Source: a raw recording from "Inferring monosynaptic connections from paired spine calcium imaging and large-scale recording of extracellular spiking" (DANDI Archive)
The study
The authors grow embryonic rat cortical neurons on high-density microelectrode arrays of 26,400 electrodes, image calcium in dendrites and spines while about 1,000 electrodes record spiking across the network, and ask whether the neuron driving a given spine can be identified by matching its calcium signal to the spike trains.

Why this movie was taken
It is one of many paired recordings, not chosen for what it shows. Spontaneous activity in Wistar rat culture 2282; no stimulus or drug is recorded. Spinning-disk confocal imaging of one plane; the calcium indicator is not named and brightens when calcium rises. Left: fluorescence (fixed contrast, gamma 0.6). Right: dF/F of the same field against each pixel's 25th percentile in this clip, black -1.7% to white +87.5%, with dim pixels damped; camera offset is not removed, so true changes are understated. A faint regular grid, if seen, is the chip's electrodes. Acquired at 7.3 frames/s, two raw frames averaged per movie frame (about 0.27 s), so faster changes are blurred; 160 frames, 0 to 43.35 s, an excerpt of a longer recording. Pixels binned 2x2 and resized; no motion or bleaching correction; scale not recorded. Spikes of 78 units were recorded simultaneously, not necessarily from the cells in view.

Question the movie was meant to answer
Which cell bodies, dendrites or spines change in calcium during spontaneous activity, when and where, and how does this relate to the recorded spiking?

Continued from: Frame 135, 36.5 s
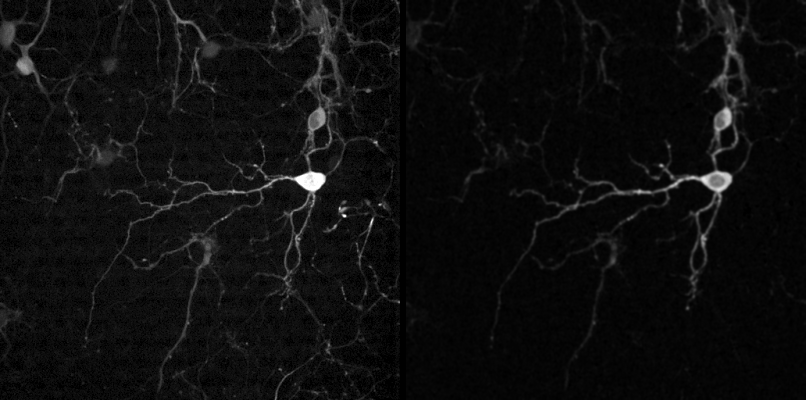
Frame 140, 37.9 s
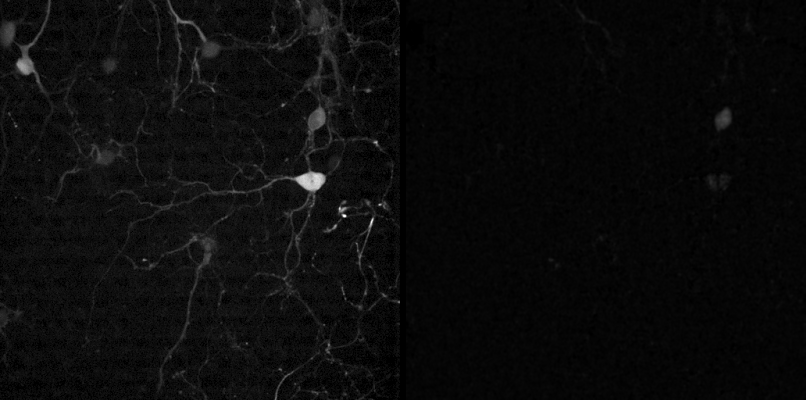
The upper two neurons keep taking in calcium for another frame after the burst begins, then the network falls silent and clears it. At 36.8 s both somata are brighter than at 36.5 s, the neighbour most of all, and its branches stay strongly raised while the lower-left and mid-left cells already fade. The upper pair therefore probably fired longer or joined slightly later. The lower-right edge process again peaks a frame after the main onset, as at 21.8 and 26.4 s, but it was already rising with the onset in those bursts, so its parent cell may fire longer rather than join late.

Dendrites then drop steeply by 37.1 s. The brightest soma is nearly uniform by then, and the neighbour by 37.4 s after its off-centre zone fills, which supports an eccentric nucleus. By 37.9 s the brightest cell is almost at reference while the neighbour's soma keeps a weak signal, as after earlier bursts; the brightest cell's higher reference probably accounts for this.

A thin process in the upper-left group stays faintly raised to 37.9 s, unlike most dendrites; slower extrusion or continued weak firing could explain this.

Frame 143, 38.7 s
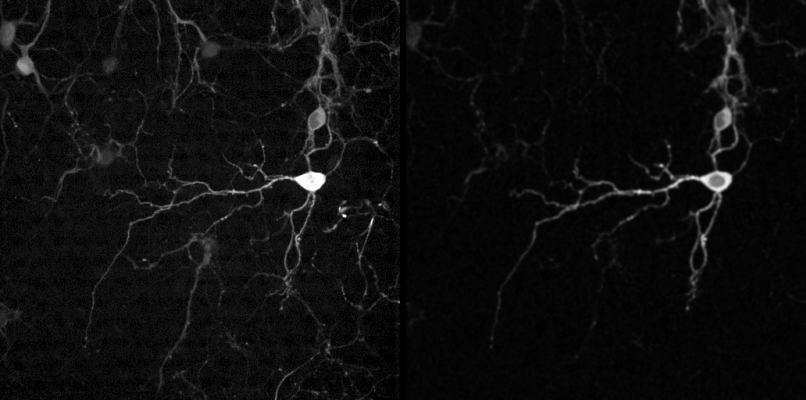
The network completes its recovery, then fires another shared burst about 2.2 s after the last began. The brightest neuron is below its reference by 38.2 s, and further below by 38.4 s along its leftward dendrite too, while the neighbour's soma is still faintly raised. Set against their levels in the long rest before 34.9 s, both somata still hold residual calcium, so closely spaced bursts can keep either from fully resting.

Nothing clearly builds at 38.4 s. By 38.7 s the brightest neuron has strong calcium out to its distal tips and the neighbour has joined, both with rims ahead of their centres, so the spread again probably fits within one averaged frame. The lower-left and mid-left cells respond only weakly, and a soma at the far upper left is faintly raised. Participation is thus graded, probably because excitation reaches some cells weakly.

The upper-left process fades slowly through 38.4 s without a fresh rise, which favours slow extrusion over continued firing.

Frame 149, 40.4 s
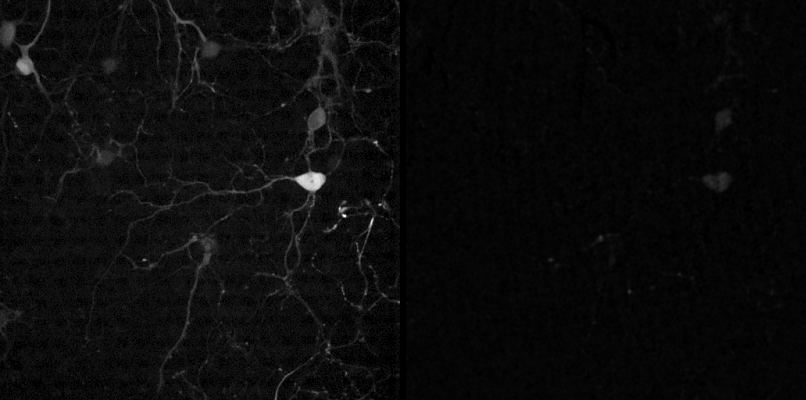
The network follows its main burst with a small volley that recruits a different mix of cells. Both upper somata keep brightening until 39.0 s, the neighbour most, while the lower-right edge process again peaks one frame after the onset. Dendrites then fade steeply by 39.3 s, before the somata.

At 39.8 s the mid-left processes are faintly raised. At 40.1 s the brightest neuron regains calcium along its dendrites and slightly in its soma, and the lower-left cell lights up along its processes more clearly than in the main burst. The neighbour's soma only keeps fading, so the branches raised above it probably belong to the brightest cell or, as the 16.9 s volley suggested, to another cell whose neurites pass there. A burst's strength in one neuron therefore does not predict it in another; each probably weighs different inputs. The mid-left lead fits an early role, but remains only a correlation.

By 40.4 s this volley has cleared from the dendrites, consistent with few spikes and little recurrent amplification. Small spots on the lower-left cell's side process linger, as before.

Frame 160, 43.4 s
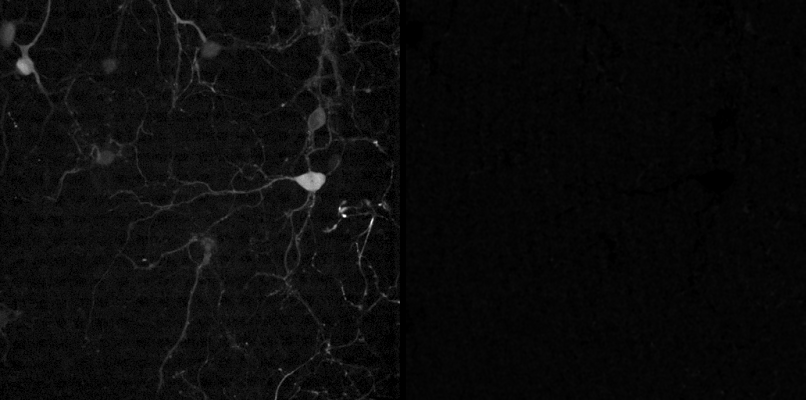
The network rests for about two seconds, then fires one brief volley in which the brightest neuron responds most, and is silent again as the clip ends. By 40.9 s that neuron is below reference while its neighbour keeps a trace, as before. At 42.3 s the brightest cell has calcium out to its fine branches and a brighter somatic rim around a darker centre. The lower-left and mid-left cells join, but the neighbour's soma barely responds, so part of the raised arbor above it probably belongs to the brightest cell and part to others. Array firing at 42.1 s is as high as in some shared bursts, so the wider network fires strongly while these cells respond little.

By 42.8 s even the brightest soma is below reference, sooner than after the large bursts. Probably few spikes brought in little calcium, so little reached the nucleus. Processes in the upper-middle are still rising then, suggesting later firing. The lower-right edge process is already faintly raised at 42.0 s, so its parent cell can also fire early, as at 18.5 s.

Recruitment thus varies between volleys. These signals mostly report whole-cell firing; no isolated spine input is clear. The volleys follow the array's firing peaks, but matching them to units still needs each unit's spike train.

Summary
These cortical neurons fire spontaneously. Spikes probably open voltage-gated calcium channels, calcium spreads through soma and dendrites, and pumps and exchangers then clear it. After a volley at 0.3 s without the upper neighbour, the network fires bursts shared by both upper neurons near 2.5, 4.1, 6.5, 9.0, 13.9, 19.1, 21.5, 24.0, 26.2, 28.6, 34.9, 36.5 and 38.7 s. The near-simultaneous rises suggest recurrent excitation. Smaller volleys fall between them, some only about a second apart (12.8 to 14.7 s), and the longest clear rest is about three seconds, before 34.9 s. Synaptic recovery may therefore favour a burst without fixing its timing.

Cells do not always join. The brightest neuron fires largely without its upper neighbour at 12.8, 14.7, 16.1, 29.7 and 42.3 s, and a volley at 16.9 s recruits neither. In each large transient, dendrites and somatic rim rise first and the somatic centre fills later; dendrites clear before somata, as at 35.2 s. By 43.4 s both upper somata are below their references.

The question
The movie answers this partly. It clearly shows which somata and dendrites change and when: the two upper neurons most strongly (24.0 s), the lower-left cell mainly along its processes, and the mid-left and upper-left cells weakly. The whole-cell pattern suggests each neuron's own firing.

The calcium follows the array at network level. Every peak of array firing of about 140 spikes per 0.25 s or more has a visible calcium volley within about a frame, and bigger peaks usually bring bigger rises (rank correlation 0.87 for the brightest neuron's dendrite over 31 peaks). The link is loose for single cells: at 31.6 and 42.1 s array firing is high but the upper neurons respond weakly or not at all. Which unit is which cell stays open, because only summed peaks are given and the units may lie outside the field.

No isolated spine input is clear. The spots beside the lower-left cell at 31.1 to 31.4 s are the best local candidates, but may be boutons. Averaging over 0.27 s, the single plane and widespread dendritic rises could hide small inputs.

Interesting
1. The somatic centre repeatedly lags the rim (21.5 to 22.4 s; 35.2 s), and in the small 31.6 and 42.3 s events it never catches up. Nuclear calcium may favour large bursts, which could affect activity-dependent transcription; in hippocampal neurons somatic calcium enters the nucleus freely (PMC1950097). The lag is well supported; its nuclear identity is likely, and dye diffusion could contribute. Test with a nuclear-targeted indicator and marker.

2. The upper neighbour joins a frame late at 13.9, 19.1 and 24.0 s and sometimes not at all, even when the array shows a network volley. This could reflect stable differences in excitability or wiring. I am fairly sure of its selectivity, unsure of any mid-left lead: its processes rise early at 18.5 and 21.3 s, but at 33.0 s no burst follows, and other cells are also early (the lower-right edge process at 18.5 s, the upper-left soma at 21.0 s). Test with faster imaging, patch recording and single-cell stimulation.

3. The brightest neuron falls below reference in pauses, along its leftward dendrite too. Its fluorescence is lowest in the longest rest, near 34 s, and higher again at later rests, so bleaching is unlikely to be the cause; frequent firing, which lifts the reference, may leave a slow calcium tail. Moderately sure. Test by silencing with tetrodotoxin and using a ratiometric indicator.

